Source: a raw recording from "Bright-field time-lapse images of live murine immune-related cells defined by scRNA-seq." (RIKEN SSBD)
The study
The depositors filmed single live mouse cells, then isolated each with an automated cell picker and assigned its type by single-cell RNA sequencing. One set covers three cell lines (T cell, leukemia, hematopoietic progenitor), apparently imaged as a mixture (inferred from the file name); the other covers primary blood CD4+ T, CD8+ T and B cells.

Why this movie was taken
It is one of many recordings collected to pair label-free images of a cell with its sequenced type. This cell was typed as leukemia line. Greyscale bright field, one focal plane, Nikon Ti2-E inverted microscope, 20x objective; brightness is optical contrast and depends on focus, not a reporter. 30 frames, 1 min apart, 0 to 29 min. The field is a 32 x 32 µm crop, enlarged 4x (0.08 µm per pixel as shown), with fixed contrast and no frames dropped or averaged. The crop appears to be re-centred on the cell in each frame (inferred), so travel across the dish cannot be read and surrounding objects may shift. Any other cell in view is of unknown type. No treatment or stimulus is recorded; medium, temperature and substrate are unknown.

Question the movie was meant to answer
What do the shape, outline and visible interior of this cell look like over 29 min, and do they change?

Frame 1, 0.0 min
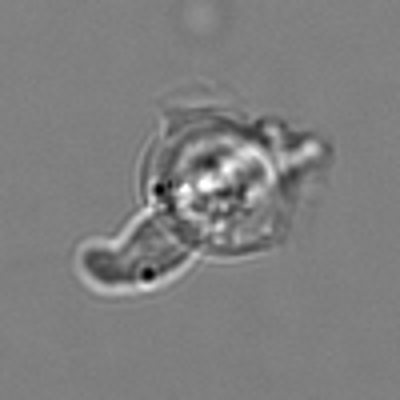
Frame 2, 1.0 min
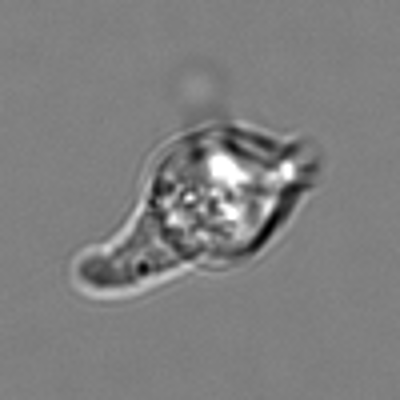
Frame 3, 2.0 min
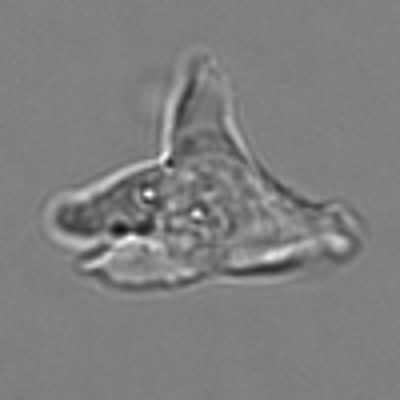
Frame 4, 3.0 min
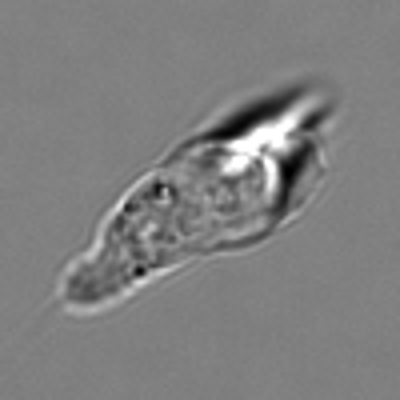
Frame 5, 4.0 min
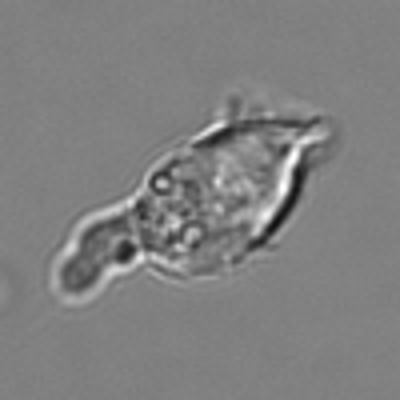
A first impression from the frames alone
The rear droplet changes side twice while keeping its axial distance, as if the rear rolls about its long axis. Seen: facing from the body toward the rear tip, the droplet lies near the left edge at 0 to 4 min, near the middle and often blurred at about 7 to 11 min, at the right edge from 12 to 22 min, near the middle at 23 min, and at or toward the left edge from 24 to 29 min. Its distance from the tip changes much less over the later part. The crossing at 22 to 24 min falls close to the end of the one-way thread sweep. Inference: a droplet held near the membrane of a rolling cylinder would cross the midline above or below focus in this way, so the rear may twist. Alternative: the droplet slides across or around the cytoplasm, or bending of the tip changes its apparent side.

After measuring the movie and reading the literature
A dark granule switches sides in cell's tail
In one crawling mouse leukemia cell, a dark granule in the tail-like rear lobe moved from the left edge to the right edge and back within half an hour, usually looking blurrier nearer the middle, but the movie cannot tell whether the tail rolled or the granule simply slid.

What cannot be settled comes first: no surface mark or z-stack exists, so the roll is untested. All claims concern one granule in one cell.

The cell crawls with a broad, changing front and a finger-like rear lobe ending in a thin thread. A dark granule in the lobe was said to change side twice at a fixed distance from the tip, as if the rear rolled.

The two side changes are there. In the lobe's own coordinates, the granule's offset from the local midline, as a fraction of half width, was -0.42 to -0.64 in frames 1-9, crossed zero between frames 10 and 11, stayed positive until frame 24, and was -0.31 to -0.51 from frame 25. Its side is safe against placement error in 29 of 30 frames. The second crossing falls between two frames and was not itself seen. The distance from the tip is not fixed: it falls from about 5.3 to 3.6 um.

The granule looks broader and softer nearer the midline, while the lobe edge stays equally sharp. This holds along the lobe axis alone and between consecutive frames, but not in every short segment: frames 5-10 show no trend in size. A path above or below focus, close to the cortex, is the likely reading; a lens effect of the lobe is not excluded.

Does the lobe roll? Other marks are mixed. The thread outside the tip tends to lie opposite the granule, but in only 10 of 16 clear frames, and the trend weakens once bending is allowed for. The lobe's bend follows the granule's side, but not beyond slow drift of both. A second granule gives four usable frames and no clear answer. Near-midline views are dark discs both early and late; particles below focus have dark centres (PMC9790903), so any roll was probably a rocking back, not a full turn. Only one of two crossings coincides with the end of the lobe's sweep.

My best guess is a granule sliding beneath the cortex of a deforming rear (0.45), with roll next (0.28). Cropping, enlargement and one-plane projection do not explain the side change, but projection is exactly what hides its cause.

Nearest known work holds endo-lysosomes at the T-cell uropod (PMC13503823). The two side changes in one cell are what is left; I found no report of axial roll of a leukocyte rear. None of five other movies could test it, and the record has no paper. Fast z-stacks with a surface bead would decide.

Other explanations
1. Rear rolls or twists about its long axis, about 0.28. For: dwell near each edge, blurred middle; the thread, an independent mark, shifts relative to the tip midline: median +0.15 um in frames 1-10, -0.55 um in 11-24, +0.45 um in 25-30 (16 clear frames, px x 0.08). Granule tends to lie on the convex side of the bend (rho -0.63). Against: thread on the opposite side in only 10 of 16 clear frames; circular-shift p 0.04-0.08 depending on the contrast cut; rho falls to -0.38 after allowing for bend, and thread lean may just reflect pull. The bend link has shift p 0.17 (0.20 using the far edge); frames 5, 6 and 29 have the wrong sign. Second droplet, 4 usable frames: from 27 to 28 it shifts n +0.68 to +0.14 while the first stays (-0.51, -0.47); roll fits only with an unseen depth flip. If it rolls, it probably rocks back: near-midline views are large dark discs both early (10) and late (26, 29), while contrast should reverse on the other side of focus (PMC9790903). Inferred.

2. Granule crosses straight through the cytoplasm, blur being a lens effect of the lobe, about 0.17. For: small distance; blur cannot be calibrated without a z-stack. Against: lobe edge stays sharp, though this does not exclude lensing.

3. Different granules taken for one, about 0.08. For: 1-min sampling, several dark granules, diameter jump 0.78 to 1.43 um between frames 4 and 5, a second one in the neck by frame 25. Against: at 24 to 25 the match keeps axial position (3.70, 3.43 um) and size (1.33, 1.19 um); the newcomer is 0.92 um.

4. Artefact of crop, axis placement or bicubic enlargement, about 0.02. n uses local edges; sign robust in 29 of 30 frames; at 24 to 25 lobe orientation is similar (87, 105 deg), so oblique shading does not explain the flip.

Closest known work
Nearest: PMC13503823 (opened at passages): endo-lysosomes gather at the uropod of migrating T cells; vesicles with labelled chemokine kept position for up to 5 min. Same: granules held in the rear of an amoeboid immune cell. Different: fluorescent labels, no side switching in the passages read. Left as new: two side changes of one rear granule, in one cell.
PMC7010256 (opened): human CLL cells with leading edge and uropod. Same: polarised leukemia cell. Different: no granule tracking in the passages read.
PMC11094012 (opened): review of organelle positioning in motile and non-motile cells, including displacement by other structures. Different: passages read give no rear roll.
PMC9790903 (opened): bright-field off-focus pattern used to read depth and rolling in sperm. Same: dark-centre logic. Different: flagellated cell in an optical trap.
PMC3808352 (abstract only): uropod retraction in neutrophils; no axial rotation in abstract.
No paper found on axial roll of a leukocyte rear.

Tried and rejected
Thread as independent mark: I first judged by eye that it did not switch; fitting a line to it showed a weak opposite-side trend (first fit a check: rho -0.68 in 28 frames, including faint and search-limit fits; refit with overlay a check: -0.54 in 16 clear frames, shift p 0.06), so that judgement is withdrawn. Relative to the hand-drawn axis rather than the tip midline the rho is -0.46 (16 frames). Not decisive: 10 of 16 frames opposite.
Bend as mark: shift p 0.17-0.20. Second droplet: 4 frames, ambiguous. Whole-frame focus change: rejected, lobe-edge sharpness unrelated to |n|. Lateral halo inflating sharpness: axial-only gradient still correlates. Within-segment blur: mixed. Cannot be run: z-stack, surface bead, droplet dye, lens-effect calibration, sampling faster than 1 min.

